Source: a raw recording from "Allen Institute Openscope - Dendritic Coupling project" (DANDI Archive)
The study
Two depths of a visual cortical area are imaged at once in awake, head-fixed mice free to run on a wheel, to test whether coupling between apical dendrites and cell bodies depends on how well visual input matches predictions. Mice were habituated to Gabor-patch sequences and natural movies, whose patterns were violated in later sessions.

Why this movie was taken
It is one excerpt of many recordings, not chosen for what it shows. Female mouse 621602 (Rbp4-Cre;Camk2a-tTA;Ai93, 165 days), anteromedial visual area; two-photon GCaMP6f in layer 5 pyramidal neurons, brighter when calcium rises. Left: nominal depth 7 µm, aimed at apical dendrites. Right: 309 µm, aimed at cell bodies. A bright cell can ghost at the same spot in the other panel (crosstalk). Movies run in their habitual forward direction: 'flower' 0.8-9.8 s, 'Touch of Evil' 10.8-19.8 s, 'worms' 20.8-29.8 s, 'Touch of Evil' 30.8-39.8 s, 'worms' from 40.8 s; 1 s blanks between. Recorded running speed is about zero throughout. 160 frames over 0-42.55 s, each averaging 3 raw frames (11.2 Hz), about 0.27 s apart. Motion-corrected and denoised by the authors; contrast fixed but set separately per panel, gamma 0.7. Scale not recorded; view may be rotated or mirrored.

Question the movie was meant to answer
When and where does calcium signal change in each plane while familiar movies play, and do changes in the two planes correspond?

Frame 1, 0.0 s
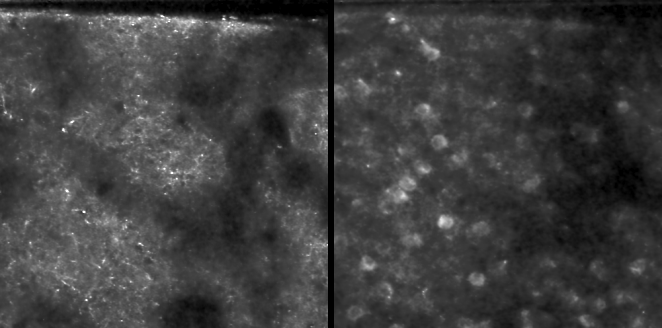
These are layer 5 pyramidal neurons of a higher visual area, each of which typically sends an apical dendrite up to a tuft just beneath the pia. From other work, the tuft receives mostly long-range feedback, while the soma and basal dendrites integrate more local and feedforward input. Spikes travelling back up the trunk, or calcium spikes born in the tuft, can link the two compartments. GCaMP6f reports the resulting calcium entry, rising within tens to hundreds of milliseconds of spiking and fading over several hundred more. The experiment asks whether familiar, predictable movies engage tufts and somata together.

Just before the first movie, the mouse is still and the network looks mostly quiet, though one frame cannot separate baseline from activity. In the superficial plane, fine processes and bright puncta form a dense felt, consistent with tuft branches, interrupted by dark bands that are probably shadows of surface vessels. In the deep plane, scattered somata appear as dim rings because the indicator is largely excluded from the nucleus, a sign of healthy cells. One soma below the central cluster is brighter and more filled, so it may be active or simply express more indicator. No tuft branch can be assigned to a particular soma here.

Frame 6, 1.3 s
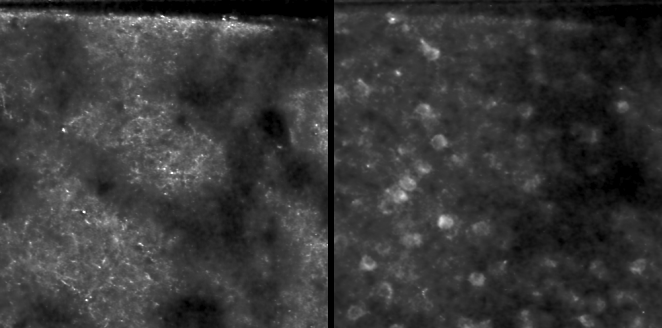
The network stays mostly quiet as 'flower' begins, and the clearest calcium changes come before the movie starts, so they look like spontaneous activity in the blank. In the superficial plane, a few fine processes and puncta at one edge start bright and fade over roughly half a second. That pace fits GCaMP6f decaying after a local rise that began before the recording, so those branches were probably active in the first frame rather than resting.

In the deep plane, a faint cell in the dark, poorly lit region brightens to a peak at about 0.5 s and is back near its starting level by 0.8 s. A small patch nearer the central cluster brightens and fades alongside it. Brief firing is likely, though single short peaks are weak evidence.

About half a second into the movie, neither plane shows a clear onset response. The bright filled soma holds steady, which favours high indicator expression over a transient. The fading branches cannot be matched to either deep source.

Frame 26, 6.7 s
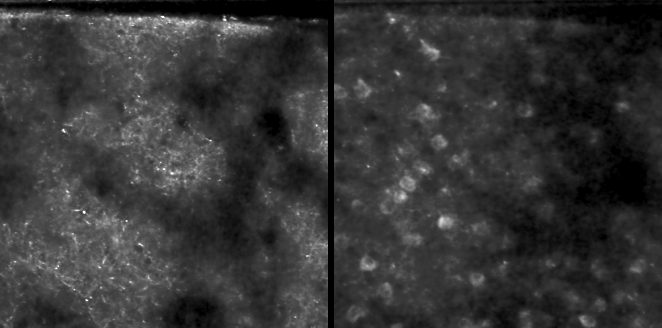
A few layer 5 neurons fire briefly at different times during 'flower', while most of the population stays near baseline. About 1.3 s after movie onset, a soma beside the steady bright cell brightens weakly, then is nearly back at baseline within about 0.3 s. A cell in the dim region also peaks at 2.1 s. The dim-region cell that fired before the movie rises again at about 3.5 s. From 3.7 to 4.0 s a different soma, near the bottom margin, flares strongly and has largely faded by 4.8 s. These transients suggest short spike bursts followed by calcium clearance, in separate cells rather than a network-wide wave.

In the superficial plane, the fine branch at the side edge that was fading in the first frames flares again with scattered puncta. They start by 1.6 s, peak at 1.9 s and are mostly gone by 2.4 s. They lie away from the soma at 2.1 s and lead it by about a quarter of a second, so neither crosstalk nor spikes travelling back from that cell explains them well. A faint deep cell elsewhere rises slightly with the branch, as it did at the start, but too weakly to claim coupling. The strong 4.0 s soma has only a faint superficial glow at its own position, probably crosstalk; its tuft may lie outside this view. In V1 layer 5, about 40% of somatic events fade before reaching the tuft (PMC6974354), so silent tufts are not surprising. One movie presentation cannot show whether 'flower' drove any of these events.

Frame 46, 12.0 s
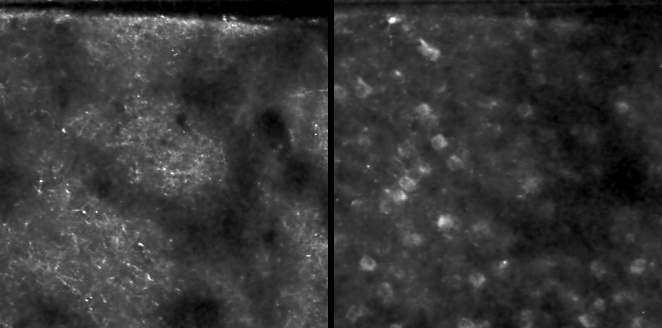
The clearest event is a brief calcium rise in part of one or a few tufts. Several short, aligned dendritic segments in a single superficial patch flare at about 10.7 s, peak near 11.0 s and largely fade by 11.5-12.0 s, consistent with a dendritic spike or a back-propagating burst invading those branches. They already reach most of their peak at or just before the onset of 'Touch of Evil' at 10.8 s. That is too early for a visual response, so this event is probably spontaneous.

A compact source in the deep plane, smaller than a soma, rises in the same frame and fades rather more slowly. It lies near but not directly beneath the segments, so crosstalk is unlikely. It may be an apical trunk in cross-section, making this the best candidate so far for coupled activity across depths, although no continuous dendrite links them.

Earlier in the blank, at about 10.2 s, a small structure near the deep plane's margin brightens and stays bright, suggesting sustained firing. A tiny deep punctum beside it peaks at 10.4 s together with superficial puncta in another position, which cannot be its ghost; this is a second, fainter candidate for activity shared across depths. The rest of 'flower' is mostly quiet, and the central somata, including the steadily bright one, barely change.

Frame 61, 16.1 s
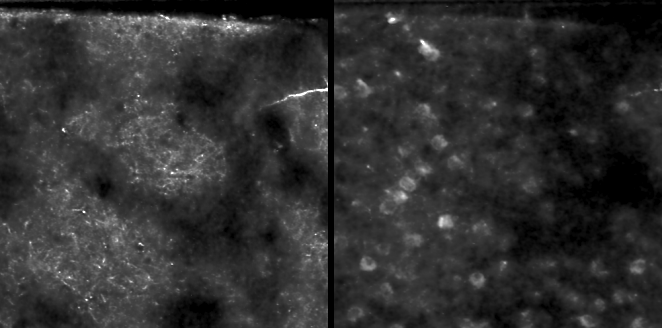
Several deep-plane neurons fire in turn during 'Touch of Evil', while a long superficial dendrite switches on late and abruptly. The elongated cell near the deep margin peaks at about 13.1 s, and the small structure beside it at about 13.4 s. The cell then fades while the structure stays bright for another second, suggesting bursts with related timing in two cells or two parts of one cell. At 14.7-15.0 s a soma on the other flank flares along with its stubby process, probably the base of a dendrite, as do a nearby punctum and a corner soma. All are much dimmer by 15.5 s, as expected for GCaMP6f after brief firing. The matching superficial glows at the margin structure, flank soma and corner soma share their positions, so they are probably crosstalk, not tuft activity.

The dendrite becomes only slightly clearer from about 13 to 15 s, when a nearby vessel shadow also changes, so tissue movement in depth may explain that part. From 15.5 s it brightens several-fold along its whole visible length within about half a second, reaching its peak at 16.1 s. That is the speed of calcium entry during a dendritic spike or burst, not drift. Its faint deep-plane twin at the same position is most likely a ghost. No convincing coupling between planes appears here.

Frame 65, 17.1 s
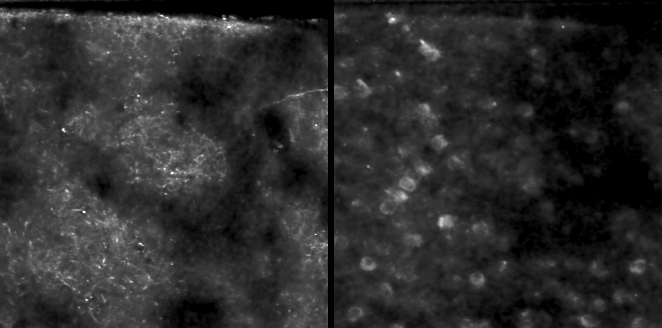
The long superficial dendrite has just finished a brief calcium rise. It stays bright to about 16.3 s, then dims along its whole visible length, losing about half its signal by 16.6 s and most of it by 16.9 s, with only a thin line remaining at 17.1 s. That pace fits GCaMP6f decay after a burst or dendritic spike in one branch. The faint deep-plane twin fades in step, supporting a ghost. Both planes also grow dimmer overall from about 15.5 to 17 s, but vessel shadows darken equally, so this is a background change rather than a fall in firing.

In the deep plane, the elongated cell near the margin and its bright tip fade after 16.3 s, consistent with another burst ending. A tiny source in the dim region brightens at 16.3 s and is nearly gone by 16.9 s. It sits beyond the dendrite's faint end, so it could be a trunk, but it peaks after the dendrite has begun to fade, and one coincidence cannot establish coupling. Most central somata stay steady.

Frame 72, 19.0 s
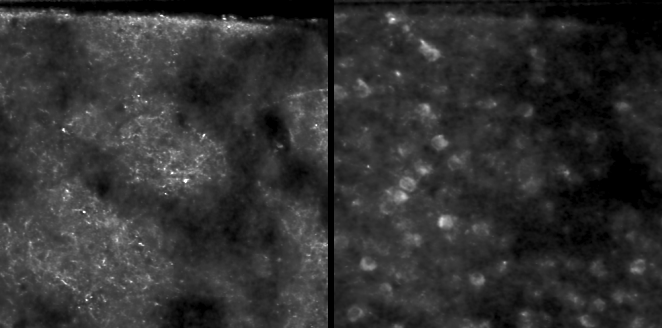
Near the end of this 'Touch of Evil' presentation, a few tuft branches and one small deep structure show calcium rises that begin together. By 18.7 s, two separate puncta in the central superficial patch have brightened, and a compact, irregular deep source, smaller than a soma, has appeared in the dim region. It strengthens by 19.0 s while the puncta stay bright. The deep source lies off to the side of both puncta, so crosstalk is unlikely. It could be an apical trunk or its branch point, with a back-propagating burst or dendritic spike linking the depths. Shared input to different cells fits equally well, because no continuous dendrite is visible.

The long superficial dendrite shows no further calcium change. It has been back near its faint level from before the burst since about 17.1 s, so its transient was complete within about 1.5 s, as expected for GCaMP6f. The steadily bright soma and most of its neighbours show no clear transient.

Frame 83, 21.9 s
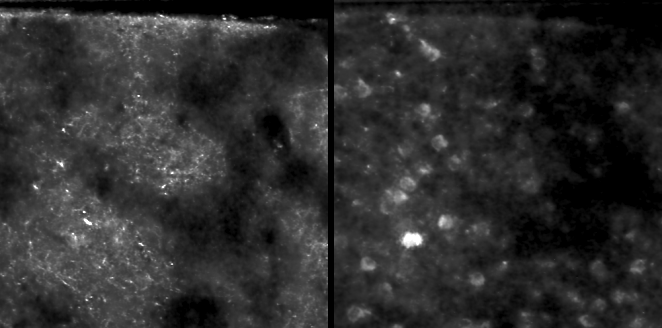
Activity picks up around the start of 'worms', with several tufts and two somata showing calcium rises in quick succession. The small deep source and two puncta noted at 19.0 s fade together by 19.5 s, keeping coupling between them possible. The blank ends with a tuft event: three separated dendritic segments flare at 20.6 s, just before the movie begins, so they cannot be a response to it. Superficial puncta and the tiny deep punctum that rose together at 10.4 s also rise together again, at 20.3 s, which strengthens the case that this pair belongs to one neuron.

One pair of segments brightens from 21.1 s. At 21.4 s others flare in the same frame as a soma near the deep margin, and by 21.9 s a further set is bright. These shifting sites suggest successive events in different branches or tufts.

Between 21.7 and 21.9 s, a previously dim, mottled soma beside the steady bright one flares so strongly that its nucleus disappears from view, probably from a spike burst. Three sharp tuft segments, well separated from one another, rise and peak with it. The diffuse superficial glow at the soma's own position is probably crosstalk, but these segments lie elsewhere and are probably real dendrites. The same soma's weak rise at 2.1 s came without them, as if only the strong burst were matched in the tuft. Shared drive remains possible.

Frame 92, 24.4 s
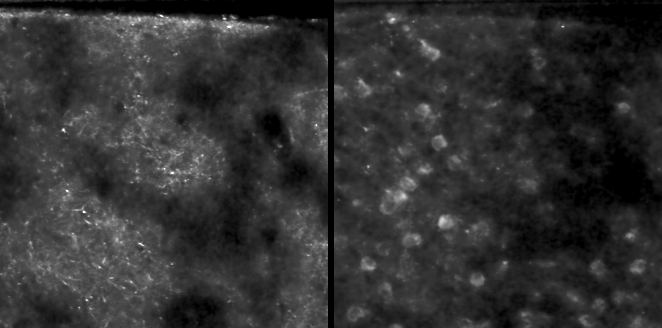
The strong event at 21.9 s ends in both planes, consistent with calcium clearing after a short burst. The soma beside the steadily bright one loses most of its signal by 22.5 s, then fades more slowly to its dim, mottled state by about 23.5-24.1 s. The brightest tuft segments have already largely faded by 22.5 s. Thin dendrites often clear calcium faster than somata because they have more membrane per volume, so this timing is compatible with one cell's burst reaching its tuft. Onset order is unresolved and no trunk is visible, so separate cells sharing input remain possible.

As 'worms' continues, deep activity is small and scattered. A soma at one flank brightens briefly around 23.5 s, and a tiny punctum beside a mottled cell peaks at 23.5-24.1 s, perhaps a dendrite in cross-section. At 24.4 s a soma in the dim region has just risen. The tufts show no comparable flare, so these events lack a clear superficial counterpart.

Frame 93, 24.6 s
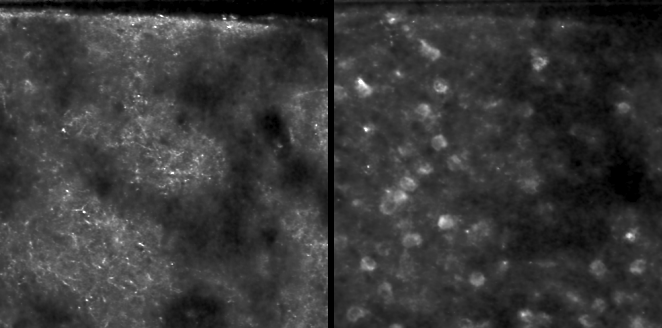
Several scattered layer 5 neurons fire almost together, the most synchronous deep-plane event so far, about 3.8 s into 'worms'. Within about a quarter of a second, a faint soma above the central chain becomes a bright ring with a dark nucleus. A soma bordering the dim region, one inside it, another near the bottom margin and the flank soma with its stubby process also brighten. Many central somata, including the steadily bright one, barely change, so calcium entry explains this better than a focus shift. Both planes also brighten slightly overall, but vessel shadows do so too, so that lift is background rather than firing.

The flank soma and the nearby punctum appear to be the pair that flared at 14.7 s during 'Touch of Evil'. They may share input, or the punctum may be a process of that cell. Common drive or local recurrent excitation could recruit the wider group.

At this moment the superficial plane shows no comparable flare. Its soft glow matching the flank soma is probably crosstalk. Somatic firing therefore starts without visible tuft activation, although those tufts may lie outside the view or respond later.

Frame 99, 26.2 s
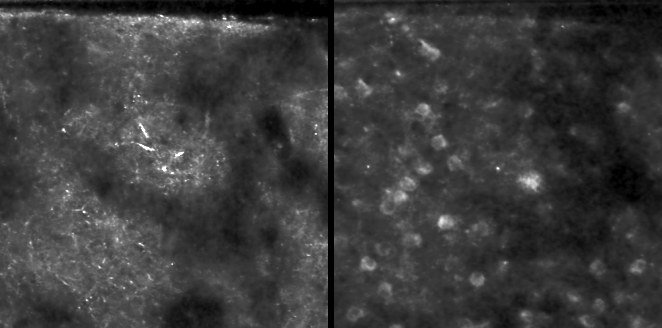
Tufts now become active, first in the wake of the synchronous somatic group and then in a new event across both planes. The flank soma, its punctum, the ring soma and a bottom-margin soma stay high or peak at 24.9 s, then fade. At 25.2-25.4 s about ten small superficial sites flare across several patches, including a forked dendrite, away from those somata, so most are unlikely to be ghosts. They lag the somatic onset by about half a second, long for a back-propagating burst, so later recruitment of other cells or tuft input fits at least as well. Superficial puncta again rise with the same tiny deep punctum beside the margin structure, as at 10.4 and 20.3 s. A third repeat of one pairing favours two parts of one neuron, although repeated shared input is not excluded.

At 26.0 s, several separated dendritic segments in the central superficial patch flare abruptly, and by 26.2 s they are brighter still. An irregular, previously faint deep source bordering the dim region rises slightly at 26.0 s and strongly at 26.2 s. It lies off to the side of the brightest segments, so it is unlikely to be their ghost; it may be a soma slightly out of focus. The tiny deep punctum that brightens too sits at the position of a bright tuft spot, so it is probably crosstalk. The tuft leads visibly, but calcium signals rise faster in dendrites than in somata (PMC6974354), so a back-propagating burst remains as plausible as a tuft spike.

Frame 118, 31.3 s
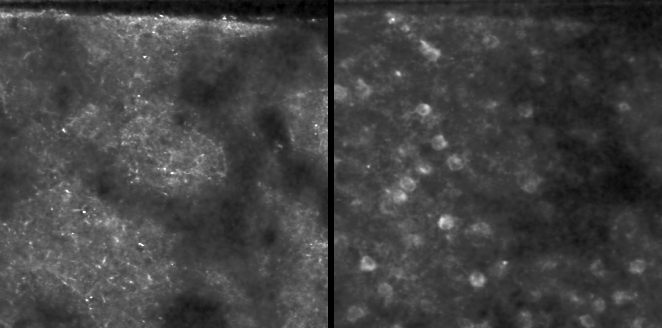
The coupled candidate at 26.2 s ends, and 'worms' closes with strong firing in single cells. The tuft segments have mostly dimmed by 27.0 s, while the deep source, which peaked a frame later at 26.5 s, fades more slowly into a mottled, soma-sized outline, supporting the reading that it is a soma. This again fits faster calcium kinetics in thin branches, whether or not they belong to that cell. The tiny dim-region source that fired at 16.3 s fires again at 27.3 s while the long superficial dendrite stays dark, so it is less likely to be that dendrite's trunk.

A bottom-margin soma flares at 27.6 s, the elongated cell near the deep margin at 27.6-27.8 s, and another soma at 28.1 s. At 28.6-29.2 s the soma at the top of the central chain fills so brightly that its nucleus vanishes and short dendrites appear, as after a spike burst; its ring is clear again by 30.5 s. The superficial blobs directly matching the elongated cell and the top soma are probably crosstalk. Two small puncta near the second blob peak with that soma at 28.9 s and have no deep twin, so they could be its apical branches, though this is tentative.

The blank is quiet once these signals fade. The repeated 'Touch of Evil' also begins quietly: no tuft flare like the one at the first onset appears within its first half-second. That earlier flare had begun by onset anyway, so both presentations argue against a movie-locked onset response.

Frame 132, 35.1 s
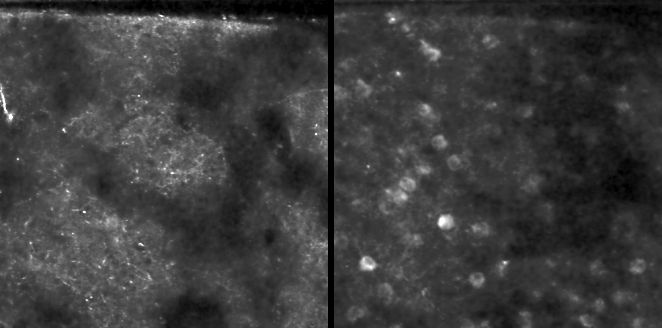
A series of deep cells and tufts becomes active about a second into the repeated 'Touch of Evil'. At 31.6 s a soma near the upper margin flares, and by 32.1 s a small deep source and two spots in the dim region have joined. Tuft segments brighten in different sets: one group at 32.1-32.4 s, another from 32.9 to 33.7 s, and a third pair only at 33.7 s. Both planes also lift overall, but vessel shadows share this, so it is background.

The small deep source is the compact one that rose with aligned tuft segments at 11.0 s. It peaks at 32.1 s and again at 33.7-34.0 s, now with a diffuse glow beside it, but only one of those segments clearly follows it and the brightest stay dark. If it is a trunk, most of those branches do not follow it every time, and the earlier coincidence may have joined different cells.

The previously steady bright soma rises at 33.2 s, hides its nucleus by 33.5-34.3 s and fades by 35.1 s. High indicator expression may raise its baseline, but its calcium still responds. The second tuft group starts before it, so only the 33.7 s pair matches its peak. At 34.3-34.5 s another soma flares strongly as the upper-margin soma fires again; both drop by 35.1 s. The marginal dendrite that flared at 1.9 s then fires a third time, from 34.8 s. The faint deep cell that rose with it before rises weakly again, slightly later. A weak coupled cell or an unseen soma is likelier than purely local entry, since in V1 almost all tuft events also appear in the soma (PMC6974354).

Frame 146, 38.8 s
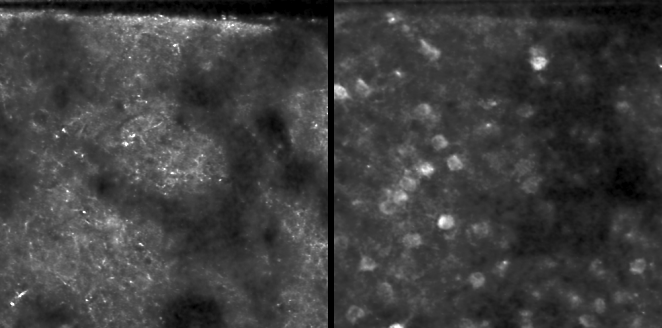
After a lull, layer 5 fires in a spreading burst about 7.2-8 s into the repeated 'Touch of Evil'. The marginal dendrite loses most of its signal by 35.9 s and the strong soma of 34.5 s fades too, leaving both planes nearly quiet until 37.7 s. At 38.0-38.3 s a soma in the central chain and one bordering the dim region brighten. At 38.8 s the second is stronger, and other somata in the chain and at two margins have joined.

Tuft segments in several separate patches flare by 38.5 s and stay bright at 38.8 s, away from the brightest somata, so most are unlikely to be ghosts. The first somata lead by about a quarter to half a second, which could suit back-propagation, but the tufts rise in step with a second chain soma at 38.5 s and may belong to later or unseen cells.

The smaller two-plane event at 18.7 s came at nearly the same point in the first presentation. Yet the two puncta and deep source active then stay dark now, and the cells leading this burst were silent then. The match in time therefore gives little support for a response locked to the scene.

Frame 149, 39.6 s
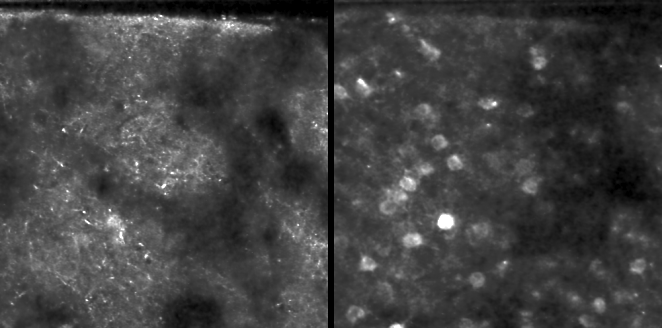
The burst passes from one set of layer 5 neurons to another as 'Touch of Evil' nears its end. Many of the tuft segments that flared at 38.8 s dim by 39.1-39.3 s, while the soma bordering the dim region peaks at 39.1 s and then begins to fade. A neighbouring chain soma and a flank cell have risen by 39.3 s, and a soma at the bottom margin keeps firing. By 39.6 s the bright soma whitens out completely, an upper soma and one near the dim region flare, and the mottled soma beside the bright one begins to rise.

The superficial glow at the bright soma's position is probably crosstalk, but sharp tuft segments beside it and in other patches also brighten at 39.6 s. They are not the segments that accompanied this soma at 33.7 s, which now stay dark, and the small deep source with its mottled glow, also active then, barely changes. The bright soma therefore fires with a different set of partners each time, so these tufts probably belong to other cells with shared input. The three segments that flared with the mottled soma at 21.9 s, by contrast, start to rise with it again. No comparable surge was noted at this point in the first presentation, weakening scene-locking for this phase.

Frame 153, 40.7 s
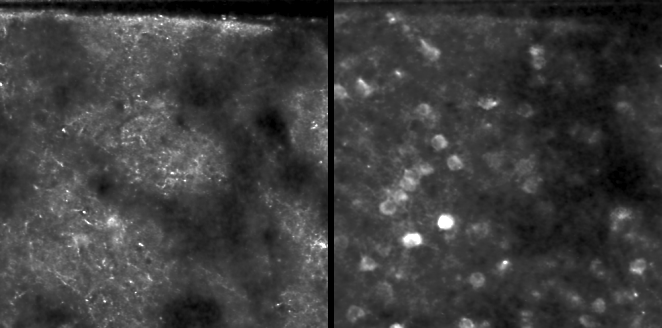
The same soma and tuft branches that fired together at 21.9 s now fire together again, across the end of 'Touch of Evil'. By 39.9 s the mottled soma next to the bright one reaches full brightness, and the same three separated tuft segments flare with it, along one side of the superficial plane. They are sharp and lie away from the soma's own ghost. Other segments around the bright soma flare too, but this trio repeats as a set. A burst in one neuron reaching several branches of its tuft is the simplest explanation; repeated shared input is the main alternative. In V1, branches of one layer 5 tuft usually rise together (PMC6974354), which fits.

The trio stays bright at 40.1 s and is mostly dim by 40.4 s. Both somata stay near the display's ceiling, yet their ghosts dim by 40.7 s, suggesting that saturation hides clearance already under way. The firing straddles movie offset, but it began before it, so an offset response cannot explain its start.

The flank cell, the soma bordering the dim region and the earlier central tuft segments also fade. In the blank, the small deep source beside its mottled glow brightens again at 40.4 s. At 40.7 s an irregular source appears beyond the dim region together with a superficial segment at that flank. Activity therefore continues without a movie.

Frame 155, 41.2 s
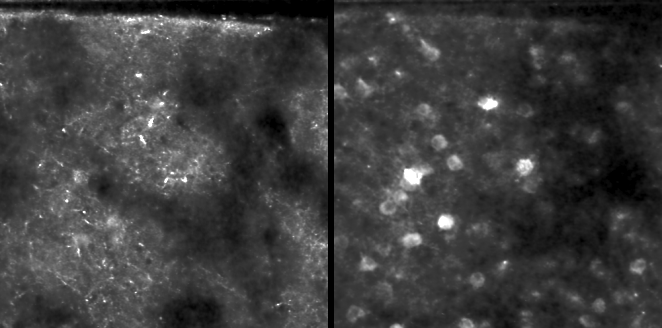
Layer 5 enters a new two-plane burst as the second 'worms' begins, with different cells taking over. By 40.9 s, about 0.1 s after onset, the mottled soma bordering the dim region and a central-chain soma have begun to rise. By 41.2 s both are strong, and a soma above them flares, while the bright soma, its neighbour and the source beyond the dim region fade.

The tufts start just as early. Many segments in several patches brighten at 40.9 s, and some in the central patch are already near their peak while the somata are only about half-way up. Others in that patch rise mainly at 41.2 s, with the upper soma. Two groups of branches therefore seem to follow different cells. Diffuse superficial blobs matching the chain and upper somata are probably ghosts, but most sharp segments lie elsewhere. Because calcium signals rise faster in dendrites than in somata (PMC6974354), this order does not show whether spikes travelled up or a tuft event came first.

This is not a repeat of the 26.2 s event, which involved a different neighbouring soma and other segments in the same patch; those stay dark now. Tufts were also active around the first 'worms' onset, but some of them had begun before it. Activity was already high here too, so an onset response is only a weak possibility.

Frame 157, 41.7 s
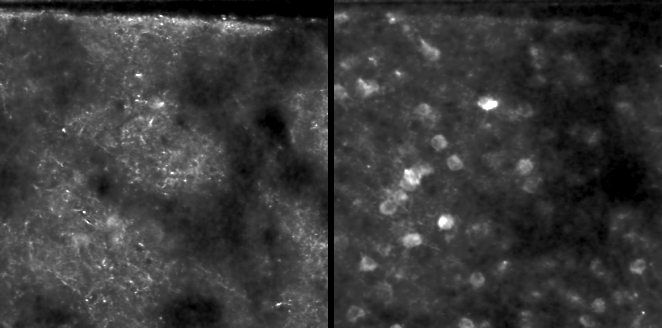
The two-plane burst is ending in one set of cells but continuing in another. The central tuft segments that rose first, at 40.9 s, have dimmed clearly by 41.5 s and merge into the background felt by 41.7 s. Over the same half-second, the chain soma falls to a mottled brightness and the soma bordering the dim region fades in steps. As in earlier events, faster calcium kinetics in thin branches explain this without showing which cell owns them.

A second pair of segments in and above the central patch, which rose mainly at 41.2 s, stays high at 41.5 s and is still visible at 41.7 s. The upper soma also stays at the display's ceiling, so continued firing and hidden decay cannot be separated there. Its smooth superficial twin at the same position is probably crosstalk and fades only slowly, much like this pair. These branches therefore suit the upper soma better than the two fading ones, though shared input could do the same.

Meanwhile, a flank cell with a short process brightens by 41.7 s, and so do a tiny deep punctum near the far corner and a short superficial segment near a margin. The last two do not share a position, so neither is the other's ghost, but one coincidence is weak evidence of coupling. The partial decline about 0.9 s into 'worms' leaves a brief onset response possible, not proven.

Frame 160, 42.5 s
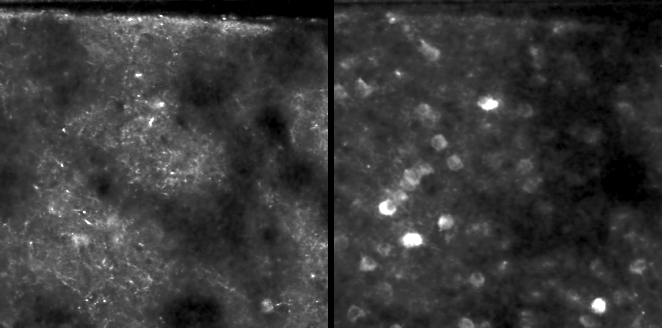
Layer 5 is recruited again about 1.2-1.7 s into the second 'worms', cell by cell rather than as one wave. By 42.0 s, the mottled one of the paired somata below the central chain flares until its nucleus is hidden, and a small mottled neighbour rises briefly, while the bright paired soma fades.

The same three tuft segments that fired with the mottled soma at 21.9 and 39.9 s rise with it a third time at 42.0 s, with few other superficial changes, and are dimmer by 42.5 s. They accompany all three of its strong bursts and none of its quiet periods; only its weak rise at 2.1 s came without them. This is the movie's best evidence that a soma and a tuft belong to one neuron, although without a visible trunk a reliably shared input is not excluded.

A soma near the far bottom corner fires by 42.3 s, and a lower chain soma only at 42.5 s. The round superficial glow matching the corner soma is crosstalk, but a few sharp segments elsewhere rise with that cell. In and above the central patch, the pair of segments that stayed high with the upper soma at 41.2-41.5 s flares again at 42.5 s as that soma's fading ghost rebrightens, suggesting that the upper soma bursts again and that these branches follow it. Renewed firing weakens the idea that this burst is only a brief onset response.

